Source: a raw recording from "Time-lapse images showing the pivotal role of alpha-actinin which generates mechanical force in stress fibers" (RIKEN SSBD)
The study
The authors use mouse C2C12 myoblasts expressing either an shRNA against all four isoforms of the actin crosslinker alpha-actinin (a knockdown, not a knockout) or a non-targeting shRNA. The dataset has confocal time-lapse of stress fibers, FRAP of GFP-actin, and phase-contrast migration movies on glass or 2.3 kPa polyacrylamide gel.

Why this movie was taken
It is one of several recordings in a single-cell migration assay comparing knockdown and control cells on the two substrates. This one shows live knockdown cells seeded sparsely on fibronectin-coated glass and grown overnight. Single panel; grey is phase contrast (Nikon BioStation IM, 37 C, 5% CO2), with no fluorescence, so alpha-actinin and actin are not labelled. There are 25 frames, 10 min apart, from 0 to 240 min; 0.441 µm per pixel, field 353 x 265 µm. No stimulus or drug is recorded. Of 7 focal planes 2 µm apart, the sharpest overall is shown throughout. Contrast is fixed, so bright halos can clip; drift and background are uncorrected. Whole-field brightness changes are probably instrumental, and stationary blurred rings or shading probably out-of-focus material or optics (both inferred). No control is shown in this movie.

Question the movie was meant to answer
How do sparse alpha-actinin knockdown cells on glass behave over 4 hours, in position and shape, for comparison with control cells and with cells on soft gel?

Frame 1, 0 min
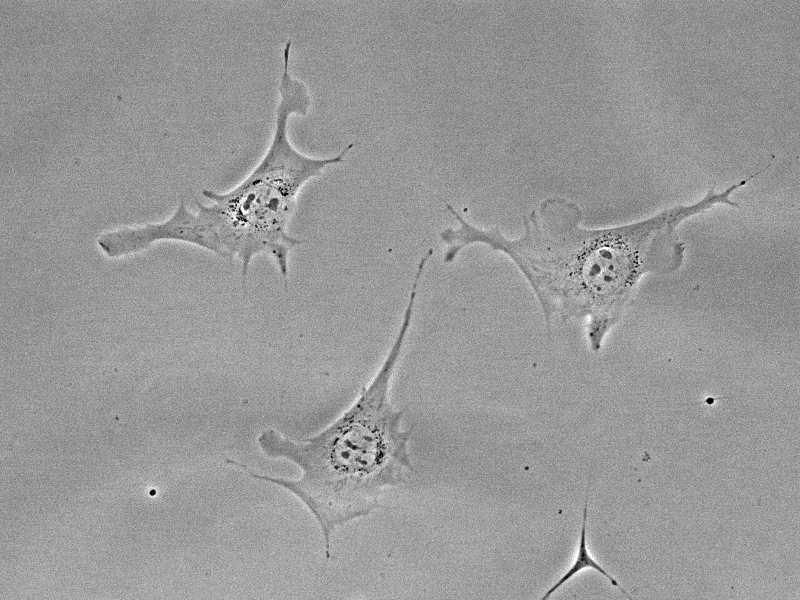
These C2C12 myoblasts crawl by pushing out actin-driven lamellipodia, gripping fibronectin through integrin adhesions, and pulling the body and rear forward with myosin contraction. Alpha-actinin normally crosslinks actin filaments along stress fibers and helps couple them to adhesions. Here its four isoforms are depleted, though some protein probably remains, and the recording asks how such cells hold shape and move on rigid glass, where strong traction is normally possible.

At the start, three cells are well spread and separate, though the lower cell's long arm ends only about 8 µm from the right-hand cell's left arm, so those two may not stay independent. Each is multipolar: several arms radiate from the body, and the edges between them bow inward, as expected when a tensed cortex hangs between anchored tips. The cells therefore probably still adhere and contract to some degree. Rounded, thin lobes on their arms and flanks look like local lamellipodia, but they point in different directions, so no cell has one obvious front. Each nucleus shows dark nucleoli and is ringed by dense granules, probably lysosomes or lipid droplets. A small three-pronged body at the lower edge shows no nucleus, and its hub is only about 5 µm thick, far narrower than the neighbouring nuclei of roughly 20 µm. It is therefore probably an anucleate cytoplasmic fragment held under tension; a recording of the overlapping field below shows one prong joined to an arm of a nucleated cell there. Without a control, I cannot yet assign the branched form of the spread cells to the knockdown, and one frame cannot show which arms are growing or retracting.

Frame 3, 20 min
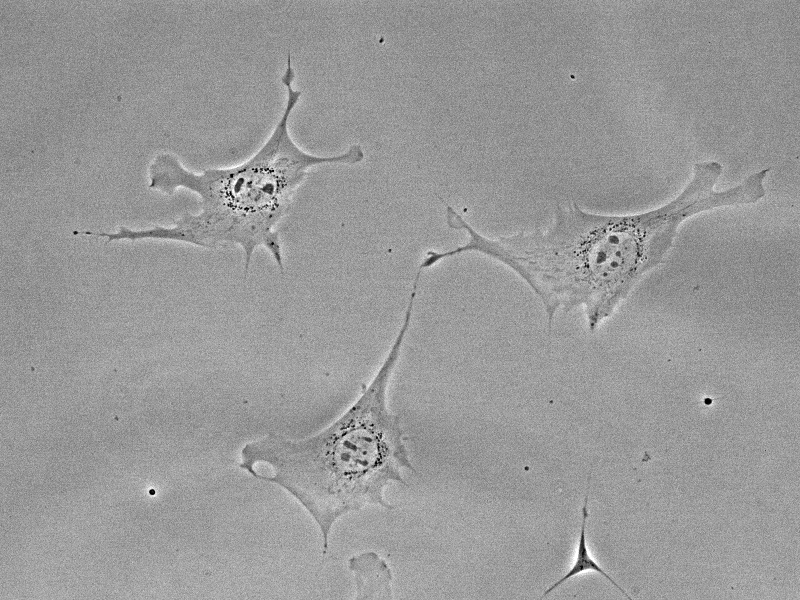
The cells are remodelling their arms much faster than they move their bodies. Lamellipodia form and collapse within 10 min, as expected when Rac- and Arp2/3-driven actin assembly outpaces adhesion in places and then gives way to contraction. In the upper-left cell, the broad end of the long left arm and the lamella on the upper arm narrow to dark, thin strands by 10 min, while a new lobe grows from the flank between them. Its nucleus shifts only about 7 µm. The right-hand cell loses its lobes on the upper edge and flank but widens its right arm, and its nucleus moves about 7 µm.

The lower cell's nucleus stays put while its two left arms meet around a gap, which new lamella is closing. Its long arm now reaches the right-hand cell's left arm, so those two are no longer clearly independent. A fifth cell's leading lamella is entering from below. The small spiky fragment barely changes. Protrusion is clearly active despite the knockdown, but front choice looks unsettled.

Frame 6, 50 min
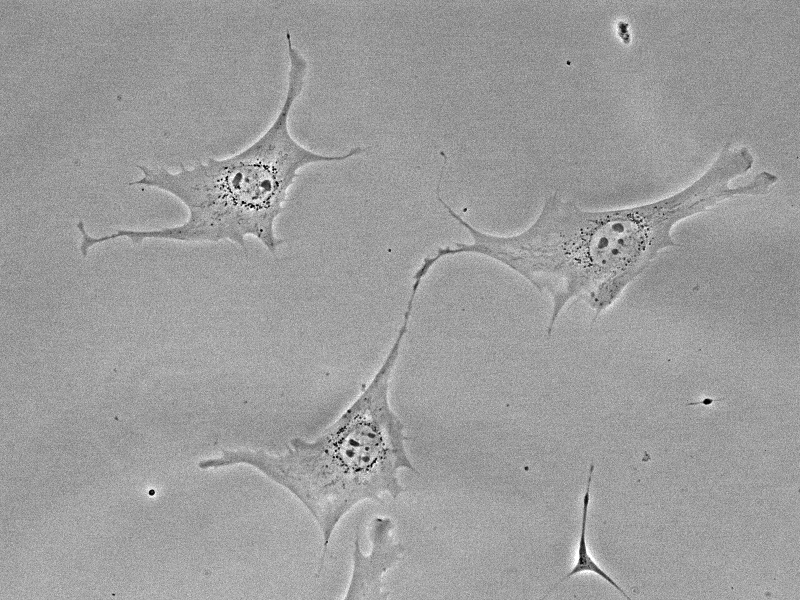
These cells keep probing in several directions while their bodies barely travel, consistent with new protrusions collapsing before they mature into a lasting front. The upper-left cell's flank lobe shrinks to a spiky remnant by 30 min, regrows by 40 and becomes ragged again by 50; its nucleus hardly shifts. The right-hand cell likewise raises and loses a lobe on its upper flank, while lamella fills in between its two right arms. Its nucleus moves about 6 µm, but mainly toward its concave upper edge with almost no rightward component, so the body is not yet following the right arms.

The lower cell closes the gap in its left arm by 40 min, then extends that arm about 15 µm in 10 min, with little nuclear movement. Growth without body advance suggests that the other anchored arms balance the pull, though weak traction could look the same.

The contact reported at 20 min is not stable: the arms separate at 30 min, meet again at 40 and form a continuous-looking strand by 50. The fifth cell's front advances about 15 µm.

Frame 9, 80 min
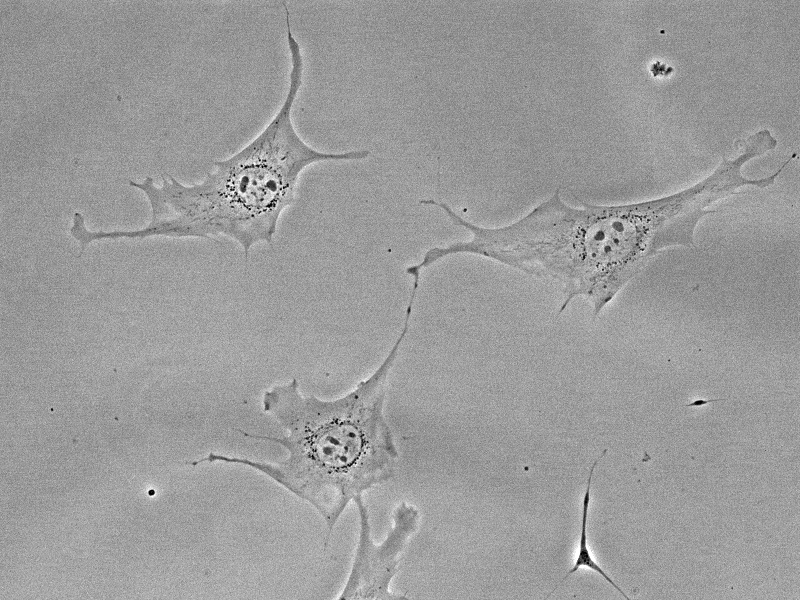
The lower cell is now showing the first coupling of protrusion to body movement. A small ruffle already marked its upper-left flank at 50 min; from 60 min this becomes a lobe that grows roughly 20 µm by 80 min, while the opposite flank pulls in and leaves a fine strand, probably a retraction fibre. Its nucleus shifts about 10 µm toward the lobe's side. The old left arm gains no ground: it still reaches out at 70 min, then thins to a strand. The long arm, still joined to the right-hand cell, thins and becomes beaded, as expected if the retreating body stretches it.

The fifth cell's front, still about 10 µm short at 50 min, reaches the lower cell's underside at 60–70 min. The ruffle therefore preceded the contact, so contact did not start this polarity, though it could have reinforced it.

The right-hand cell's nucleus stays put, though its arms keep switching between lobes and thin tips. The upper-left cell likewise regrows and loses its flank lobe without travelling.

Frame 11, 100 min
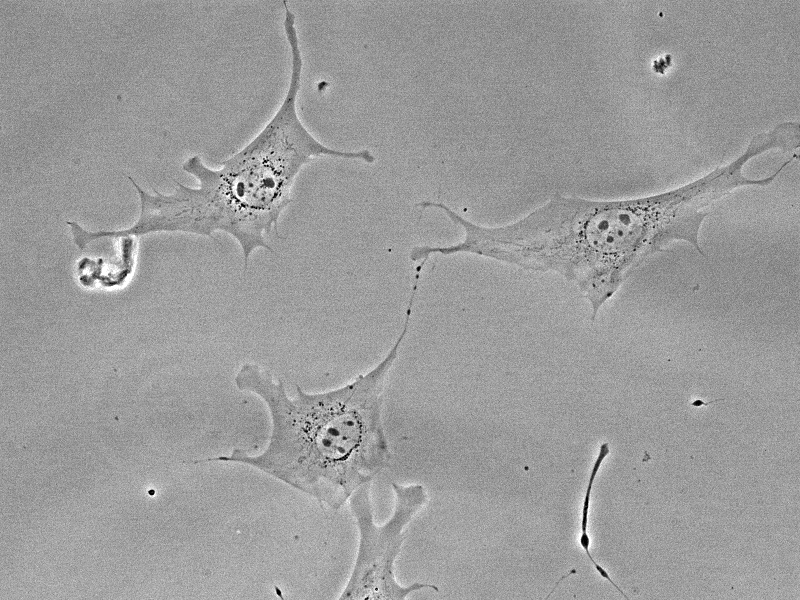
The lower cell is sustaining the polarity it began at 80 min. Its upper-left lobe advances about another 14 µm while the old left arm thins to a fine strand and the lower tip pulls in. The nucleus follows only about 5 µm, and granules gather on its lobe side, so the cell interior may be reorienting too. Retraction of competing arms suggests that myosin contraction still works after the knockdown; in other work, depleting alpha-actinin lowered traction on the matrix without lowering myosin activity in stress fibers (PMC11347286). The strand to the right-hand cell stays joined but grows more beaded, consistent with a stretched, cytoplasm-poor tether.

The right-hand cell extends its upper-right lobe to the field edge, with its nucleus moving about 4 µm, too little to call migration. The upper-left cell raises another short flank lobe without travelling; drifting debris passes its left arm without an obvious response.

The anucleate fragment changes abruptly. Its hub empties into a spindle-like swelling about 8 µm farther up as the upper process thickens and gains a blunt tip. By 100 min one lower prong has separated and its bead-tipped end has drawn back. A recording of the overlapping field below shows that this prong was the strand to the fifth cell, so losing that pull probably lets the fragment straighten while its cytoplasm shifts upward.

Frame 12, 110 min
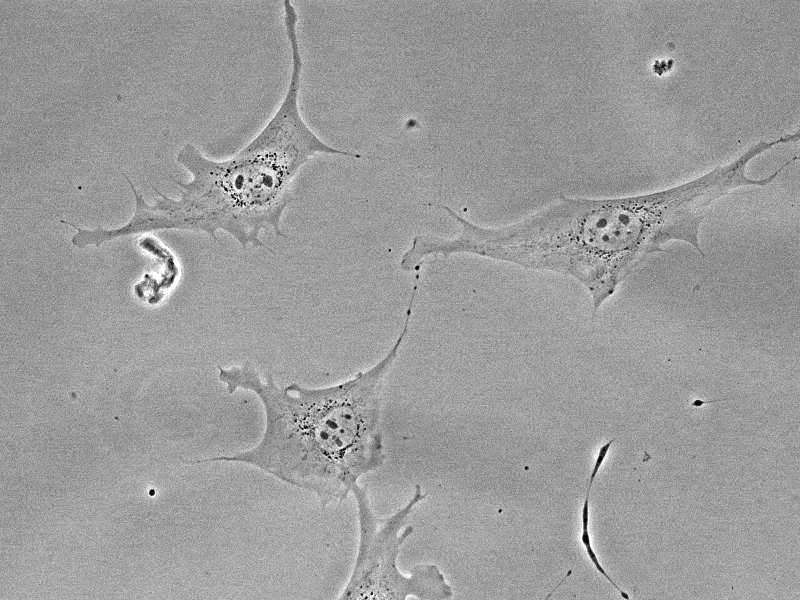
The lower cell keeps its upper-left polarity, but its front is becoming less stable. The lobe tip reaches another 7 µm or so outward while its smooth rim turns jagged, with short spikes and scalloped edges between them. That suggests uneven retraction between a few points that still grip the fibronectin. The nucleus follows only about 3 µm, and the old left arm remains a fine strand.

The other cells show how quickly protrusion can be reassigned. The fifth cell's right branch collapses from a blunt lamella to a spike, while a broad lobe spreads from a thin process lower on the same side. The right-hand cell's upper-right lobe thins as its left arm tip, beside the beaded tether, fans out; its nucleus stays put. Competition for shared actin machinery could explain such swaps, but this is a guess. The upper-left cell withdraws its right process by about 6 µm to a thin, dark-tipped spike.

The anucleate fragment's swelling flattens and its remaining lower process thickens, so cytoplasm is redistributing along it; the fragment itself is not migrating.

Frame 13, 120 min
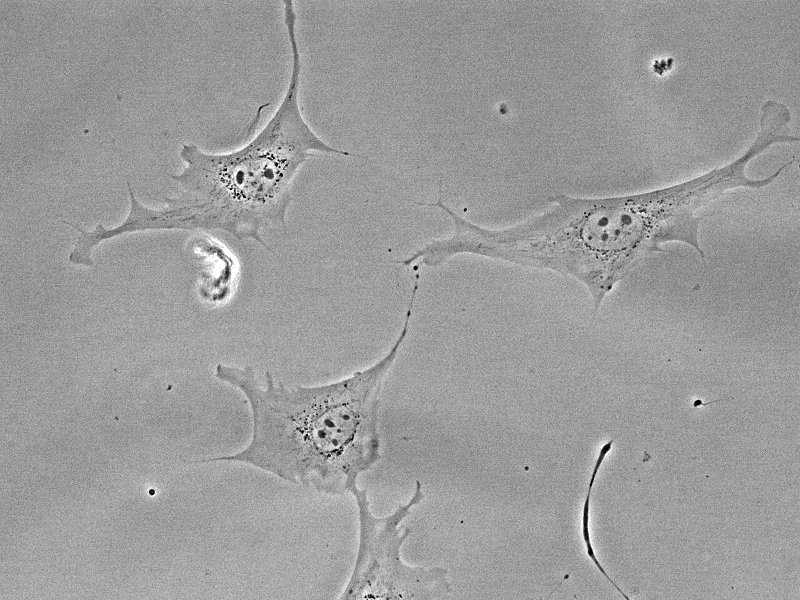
The lower cell is consolidating its front instead of extending it. The upper-left lobe's tip gains almost nothing, but lamella fills the notch where the lobe joins the body, and the concave edge below it moves outward about 5 µm. The old left arm pulls in slightly, while the nucleus shifts only about 2 µm toward the lobe. Actin assembly is therefore probably broadening the base behind a stalled tip, so the ragged rim I noted at 110 min has not led to the front's collapse.

The right-hand cell reverses its last swap: the left fan beside the beaded tether collapses to a thin tip, while a rounded lobe spreads from the upper-right arm, about 16 µm long. Its nucleus stays put, which again fits protrusion competing between ends without a lasting winner. The upper-left cell spreads a lobe from its left arm tip as its flank lobe shrinks.

The fifth cell's lower lobe loses its smooth, rounded edge and becomes ragged. The anucleate fragment's swellings merge into a smoother spindle, supporting cytoplasm redistribution.

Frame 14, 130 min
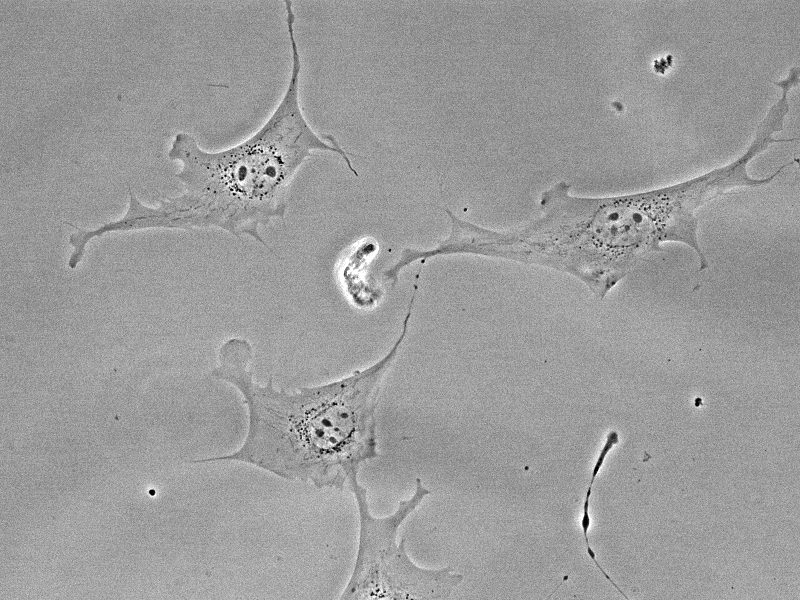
The lower cell restarts its front after the stall at 120 min. The ragged upper-left tip puts out a smooth, rounded lamellipodium that reaches about 12 µm further in 10 min, turned more upward than before. Fresh branched-actin assembly probably began beside the old tip, whose point remains as a corner at the lobe's base. The nucleus moves at most about 2 µm, so the new lobe is not yet pulling the body.

The right-hand cell now protrudes at both ends together: its upper-right arm lengthens about 15 µm, the left arm tip fans out past the beaded tether, and a small lobe rises on the upper flank. This weakens my guess that its ends compete for a limiting actin supply. Its nucleus shifts about 5 µm, its largest 10-min step so far and the first that is mainly rightward, though one interval cannot show whether a run is starting.

The upper-left cell rounds up its flank lobe again as its left tip narrows. The anucleate fragment's smooth spindle beads again, so that smoothing was transient.

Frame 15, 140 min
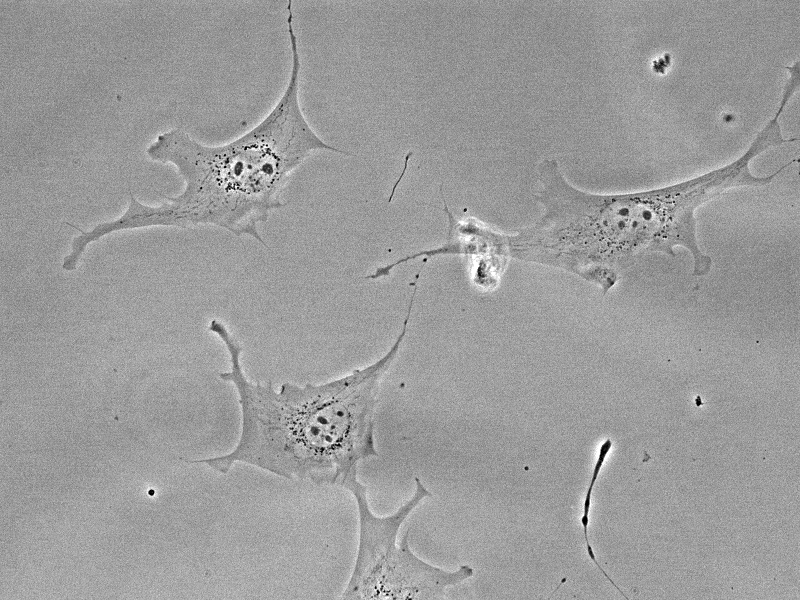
The lower cell's new front fails to spread into a stable lamella. The rounded lobe that reopened it at 130 min has narrowed to a stalk with a dark, blunt tip, although the tip lies roughly 12 µm farther out. Side lamella was probably withdrawn while the end kept advancing. Thin lamella returns at the base of the old left arm, so that competing site is not extinguished, and the nucleus moves only about 2 µm.

The upper-left cell extends its flank lobe about 10 µm. Its short right process stays a fine point, its apparent shortening being only a drifting fibre that has left it, so front growth is not yet paired with rear retraction. Its nucleus shifts only about 2 µm, so this is not yet migration.

The right-hand cell broadens its upper-flank lobe while the left arm grows longer but thinner. Its nucleus moves another 4–5 µm rightward, making a slow drift more plausible. Debris now overlies that arm without visible collapse. The tether between its end beads has become so fine that it is barely resolved.

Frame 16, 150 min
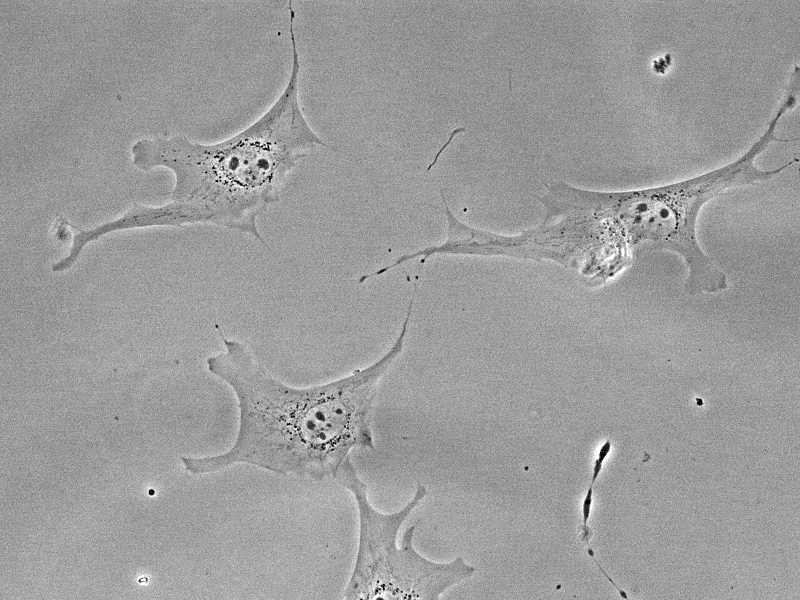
The right-hand cell now looks polarised and moving, so the slow drift suggested at 140 min is holding. Its nucleus shifts about 7 µm rightward, its largest step in three same-direction intervals, while its lower-right stalk broadens into a lamella reaching about 10 µm further. Its upper-flank lobe shrinks and the far end of the left arm thins to a beaded strand, consistent with a trailing rear. Debris now hides the small underside lobe.

The lower cell rebuilds its front from the base: the advanced stalk collapses to a thin fibre still anchored at its old tip, while broad lamella spreads behind it. The old left arm also refills, so the front still has a rival, and the nucleus moves only about 2 µm. The tether is reduced to beads linked by a strand at the limit of what phase contrast resolves, so a break cannot be inferred.

The upper-left cell's flank lobe gains about 7 µm as its right process shortens, with the nucleus following about 3 µm.

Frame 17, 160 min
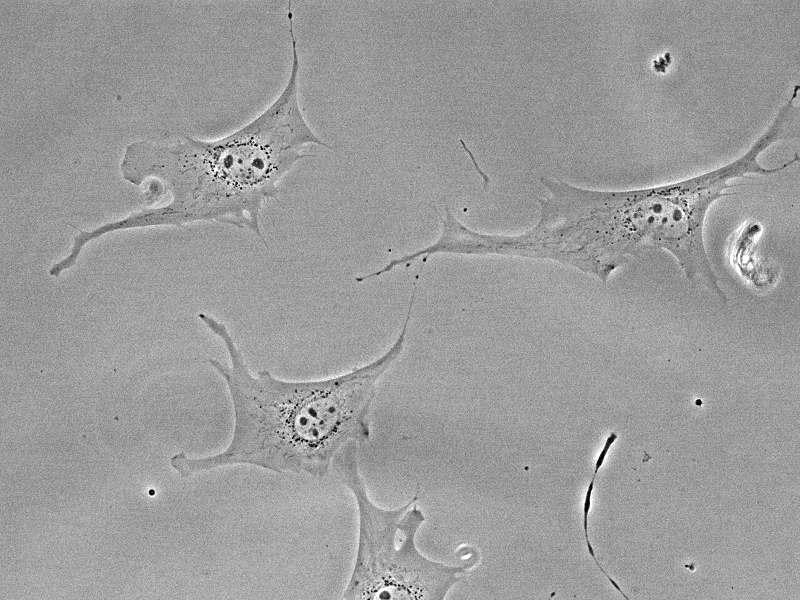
The right-hand cell keeps carrying its nucleus rightward, by another 6–7 µm, in a fourth same-direction interval, but its front and rear are not moving in step with it. Its lower-right lamella loses the blunt end and narrows to spikes, while the flank edge above it advances about 4 µm and the upper-right arm widens. The left arm tip stays put, so the body is probably being pulled forward against a still-anchored tail. The debris has drifted off, exposing a pointed underside with no obvious damage.

The lower cell's rebuilt lamella splits into two narrow prongs, the longer reaching about 8 µm past the old fibre tip. Its old left arm also gains about 5 µm, and the nucleus follows only 3–4 µm, so protrusion again fails to stabilise as a broad sheet.

The upper-left cell's flank lobe gains about 5 µm and its nucleus 2–3 µm, extending a slow leftward bias. The fifth cell's two right-hand lobes meet around a gap as its nucleus enters view.

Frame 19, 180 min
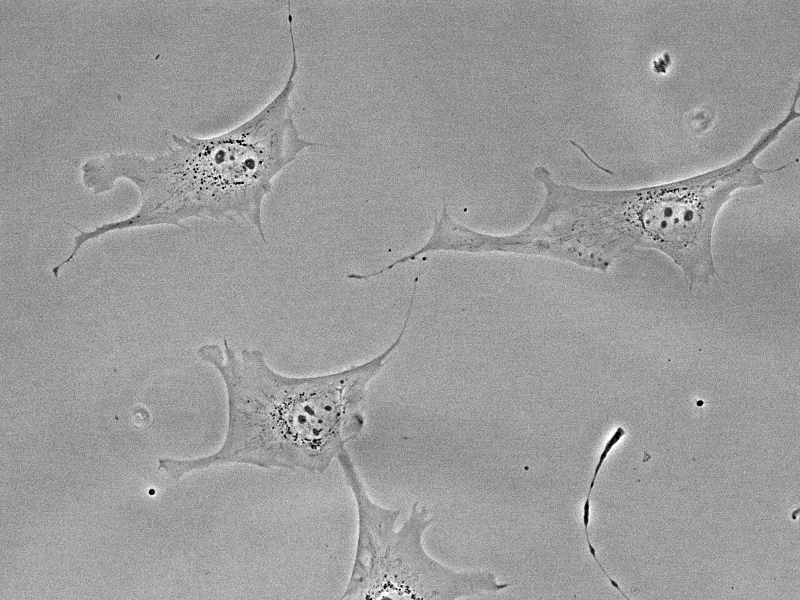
The upper-left cell is now building the most persistent front in the field, but its body still lags. Its flank lobe advances about 8 µm in each interval, roughly 17 µm in all, with a broad tip on a narrowing stalk, while the old left arm thins but stays anchored. The nucleus follows only about 4 µm, so traction at the tip probably cannot yet overcome the other attachments.

The right-hand cell's rightward run slows: its nucleus moves about 3 µm, then slightly less. Its lower-right spikes shorten and fill in to one broader, ragged lamella, and the upper-right arm spreads briefly at 170 min before thinning. The left tail remains attached, which could be holding the body back.

The lower cell withdraws its long prong into several short, blunt lobes as the rival left arm gains about 5 µm; its nucleus barely moves. The fifth cell's enclosed gap opens by 180 min, and its lower lobe lengthens to a point as the upper becomes ragged. The anucleate fragment's tip fans out only transiently.

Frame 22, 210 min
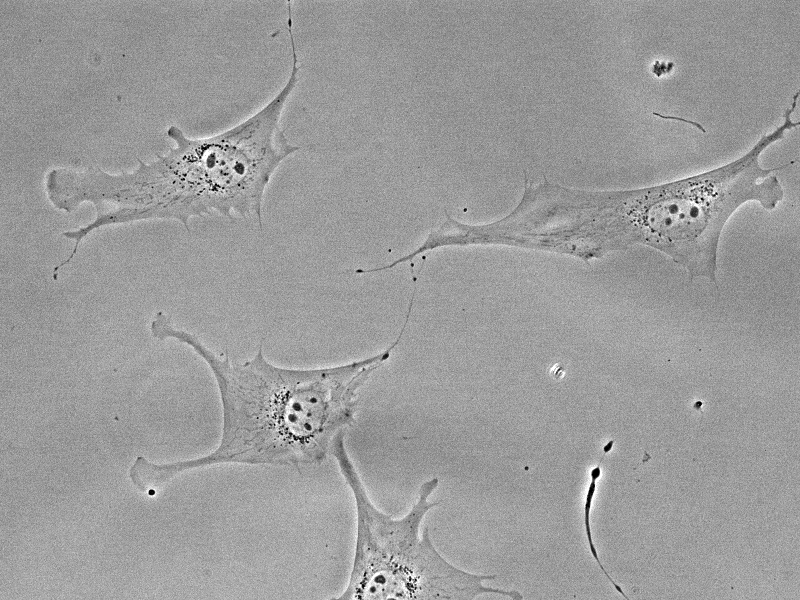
The upper-left cell is converting its stalked front into a broad one. The lobe first pinches to a dark, pointed tip at 190–200 min. New lamella then spreads beside that tip, and by 210 min a smooth, rounded front lies about 16 µm beyond its 180 min position. The notch between lobe and old left arm fills by roughly 20 µm, so actin assembly is probably widening the base too. The nucleus follows only about 5 µm.

The lower cell extends two fronts at once: its upper-left arm grows about 25 µm and the rival left arm about 12 µm, both ending in lobes. Its nucleus moves about 4–5 µm leftward with granules crowding that side, while its right arm narrows to a fibre with a dark knot, consistent with rear contraction. The fifth cell is following it: its nucleus advances about 9 µm toward the lower cell behind an arm that now forms a thick, taut strut to the lower cell's rear.

The right-hand cell's run has nearly stalled: its nucleus moves about 3 µm, its flank lobe collapses to spikes, and a new lobe sprouts near its upper-right arm. The anucleate fragment merges into a spindle at 200 min, then its upper end draws back, leaving a bead on a thin thread.

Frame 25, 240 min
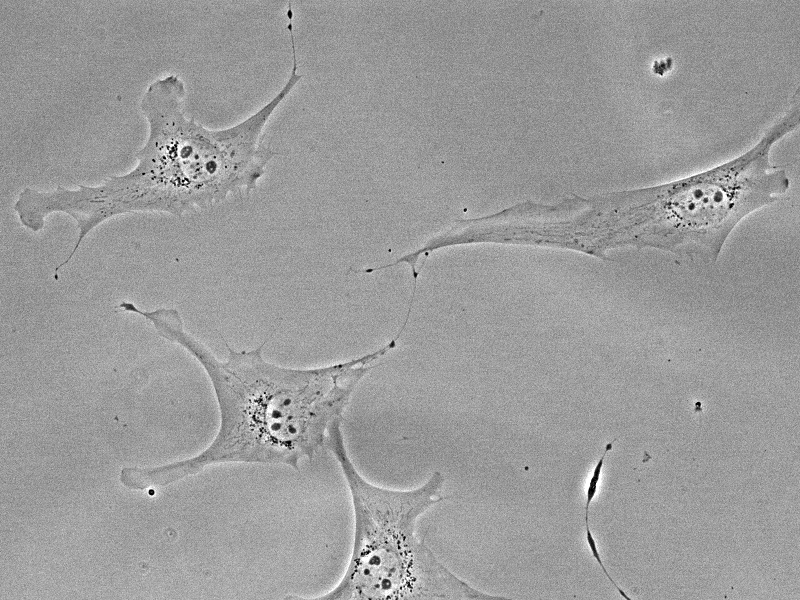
The bodies of several cells are now catching up with their fronts, so protrusion is at last being converted into net movement. The upper-left cell's nucleus advances steadily, about 4 µm per interval and 12 µm in all. Its broad left front narrows to a ragged tip at 220 min but keeps gaining ground, then rounds up again about 13 µm further out. Its right flank pulls in, but the upper arm stays anchored and a rival lobe rises about 25 µm from the upper flank, so polarity is still shared.

The right-hand cell's near-stall at 210 min was only a pause: its nucleus moves about 12 µm onward, spread over all three intervals, while its tail tip stays fixed and the body elongates. The lower cell's nucleus shifts about 8–9 µm leftward; its left arm thins and refills, and its upper-left arm ends in a dark point. The fifth cell's nucleus moves about 9 µm toward it. The beaded tether still links the lower cell to the right-hand cell's tail by a fine strand.

The depleted cells can therefore still translocate on glass, though tails release slowly and fronts compete. Whether this reflects the knockdown needs the control movies.

